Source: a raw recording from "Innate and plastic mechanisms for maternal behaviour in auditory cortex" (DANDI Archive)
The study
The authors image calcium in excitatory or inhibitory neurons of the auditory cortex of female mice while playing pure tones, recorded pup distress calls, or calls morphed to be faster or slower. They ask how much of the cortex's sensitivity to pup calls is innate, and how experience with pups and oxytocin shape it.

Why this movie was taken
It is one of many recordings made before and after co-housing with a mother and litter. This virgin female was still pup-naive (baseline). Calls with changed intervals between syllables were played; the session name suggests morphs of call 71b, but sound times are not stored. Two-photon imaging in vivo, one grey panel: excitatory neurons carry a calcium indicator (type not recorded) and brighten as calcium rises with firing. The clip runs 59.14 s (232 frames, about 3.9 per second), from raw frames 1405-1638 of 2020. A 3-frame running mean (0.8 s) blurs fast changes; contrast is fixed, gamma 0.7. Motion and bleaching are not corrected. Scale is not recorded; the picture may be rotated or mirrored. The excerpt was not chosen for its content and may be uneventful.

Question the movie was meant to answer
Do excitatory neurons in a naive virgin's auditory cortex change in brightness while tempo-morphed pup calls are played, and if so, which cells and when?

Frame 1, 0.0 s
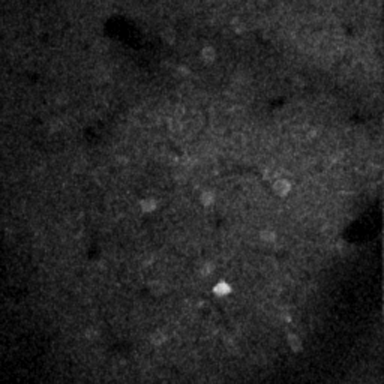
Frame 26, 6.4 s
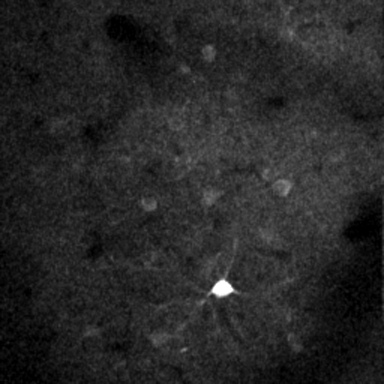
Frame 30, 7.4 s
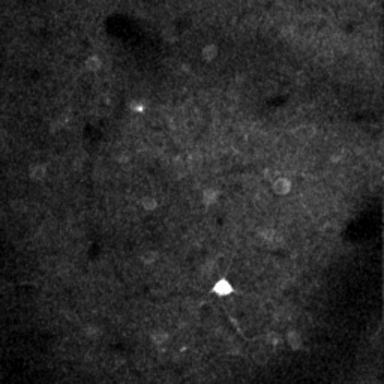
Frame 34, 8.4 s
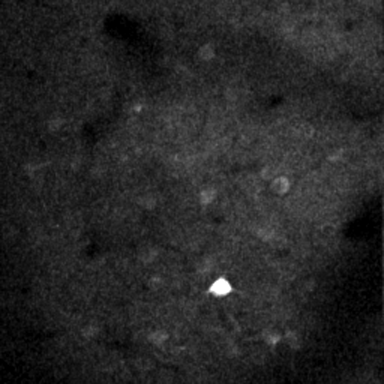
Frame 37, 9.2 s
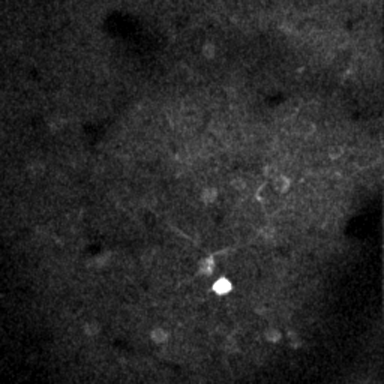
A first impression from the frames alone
A recurrent hot segment sits on the path of the bright cell's dendrite but also lights without it. Seen: the segment that flares at 39.4 s is at the same place faintly at 0-3.3 s, again at 13.3 s, and is the brightest point along the lit dendrite at 6.4-7.4 s. The lateral dendrite lit at 23.0-23.6 s appears to pass through it. At 13.3 and 39.4 s it lights while the rest of that branch is dark, and it does not relight at 43.3 s. Established: dendrites can support local regenerative or synaptic calcium events. Inference: this could be a repeatedly active input site on the bright cell, partly independent of its somatic bursts. An axon or dendrite crossing that branch would look the same. The notes treated the 39.4 s event as isolated.

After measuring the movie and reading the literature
Flickering spot beside neuron mostly ignores its bursts
A tiny spot next to a bright brain cell flickers in three recordings of the same place, but in six of nine bursts that lit the cell's branches it stayed dark, so it may belong to another cell's fibre, though this cannot be settled from a single image plane.

A pyramidal cell that bursts usually carries calcium into its basal dendrites, so a spot on a dendrite that glows while the cell is quiet can mark a local input. The first reader proposed such a site beside the brightest neuron here. The deciding test, a z-stack or single-cell label showing which cell owns the spot, cannot be run.

The spot is real. It flares four times in this movie, the last at z 12, and eight times over three recordings of the same field in one mouse, always within about 3 px of one point. In-plane motion at the event frames inspected was sub-pixel. The running mean blurs timing over 0.8 s but cannot place a flare at the same site in three recordings. Projection is different: one optical section can lay an unrelated fibre on a dendrite, and that is exactly what is unresolved.

Does it follow the bright cell? Of 21 burst onsets, 9 visibly lit the cell's branches. The spot stayed dark in 6 of the 9, while two branch sites well beyond it each rose in 8 of 9. At 23 s those branches reached z 4-6 and the spot zero. Seven of its eight events were not at a burst onset. So the spot is largely independent of somatic bursting; this part of the reading holds.

The evidence against full independence must be stated. A rise appears at or near the site in 3 of the 9 bursts: at 6.4 s here and once in each other recording. The mean over the 9 is +0.77 z, p 0.14 by circular shift, but p 0.047 when the spot's own large flares are clipped from the null. A tail along the lower-left branch persists without the 6.4 s frames, and the soma rose modestly at 39.7 s. Over all 21 onsets the mean is +0.25, p 0.28, but 12 of those hardly lit the branches. Controls were picked from the bursts, so they show sensitivity only.

My best guess, inferred, is a bouton or fibre piece of another labelled cell (about 65%). Flaring puncta are common here (58 sites, 43 repeated, somata included). Against this, no parent fibre was found. An input site on the bright cell (about 20%) or its own dendrite drifting through focus (about 13%) remain; the focus check was inconclusive.

Local dendritic and spine transients are already shown in single-cell labelled auditory cortex neurons (PMC5928246), and spine events without global activity in motor cortex (PMC6821494). The source paper could not be opened. With no sound times, no link to pup calls is testable. The finding is real, ordinary and of unsettled ownership.

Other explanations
1. Input site on the bright cell, a spine or local shaft event (about 20%). For: place, tilt near the soma-to-lower-left line (31-52 deg), rises in 3 of 9 branch-lit bursts, the tail, the small soma rise at 39.7 s. Against: silent in 6 of 9 such bursts while two more distal sites each rose in 8 of 9; at the 8 events the soma change is spread over percentiles 13-98, with only the 6.4 s one extreme, so no consistent partner signal. A branch that does not admit calcium with back-propagating spikes (PMC8979587) or a spine off the lit plane could rescue it.
2. The bright cell's own dendrite moving in and out of focus, with ordinary invasion (about 13%). For: one plane; explains a response in 3 of 9 bursts; the proximal lower-left branch is also dark at 23 s. Against: lights at 3.3 and 39.7 s with branches dark. My static-pattern check (correlation 0.77-0.87) found no switch but had no positive control.
3. Noise, motion or display (under 1%). Against: z 12, same place in three recordings, sub-pixel shift at the event frames inspected.
4. Sound-driven input: untestable, sound times not stored.

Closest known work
Nearest: PMC5928246 (passages opened): auditory cortex of behaving mice, single-cell labelled L2/3 neuron; spontaneous local dendritic and single-spine transients. Same area and kind of event; there single-cell labelling settles ownership, here it is unknown. What is left as new is only this one site seen in three recordings of one mouse.
PMC6821494 (passages opened): motor cortex; activity restricted to single spines occurs, isolated branch events are rare and almost absent in L2/3 dendrites; processes traced, z-shift corrected.
PMC8979587 (passages opened): slices; some L2/3 branches show no spike-evoked calcium. Needed to keep the segment on the bright cell.
PMC9233502 (passages opened): auditory cortex L2/3 basal and tuft dendrites under anaesthesia, followed to soma with z-stacks; no such spot in passages read.
PMC6664352 (passages opened): review; boutons report presynaptic activity, spines synaptic input, and basal dendrites correlate with somatic firing.
PMC6974354 (abstract only): strong soma-dendrite coupling in V1 L5 cells.

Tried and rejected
My first soma box was misplaced (rows 308-322); its a check trace was discarded. My first draft said the spot 'almost never' follows bursts over 21 onsets; 12 of those barely lit the branches and are uninformative, so the count is now 9. I also called all five control sites 'further out'; only two clearly are (about 56 and 62 px from the soma), the rest lie at a similar distance. Orientation (segment 24-54 deg over eight events, lateral branch nearly flat) argues against the lateral branch but not against the lower-left one. The search for a parent fibre gave scattered peaks of 0.54-0.59 and no continuous fibre, which counts against a traceable axon in this plane. The focus check was inconclusive. Chance overlap with the cell's branches (0.7 sites above 12, 0.3 above 20) is approximate: plausible, not expected.

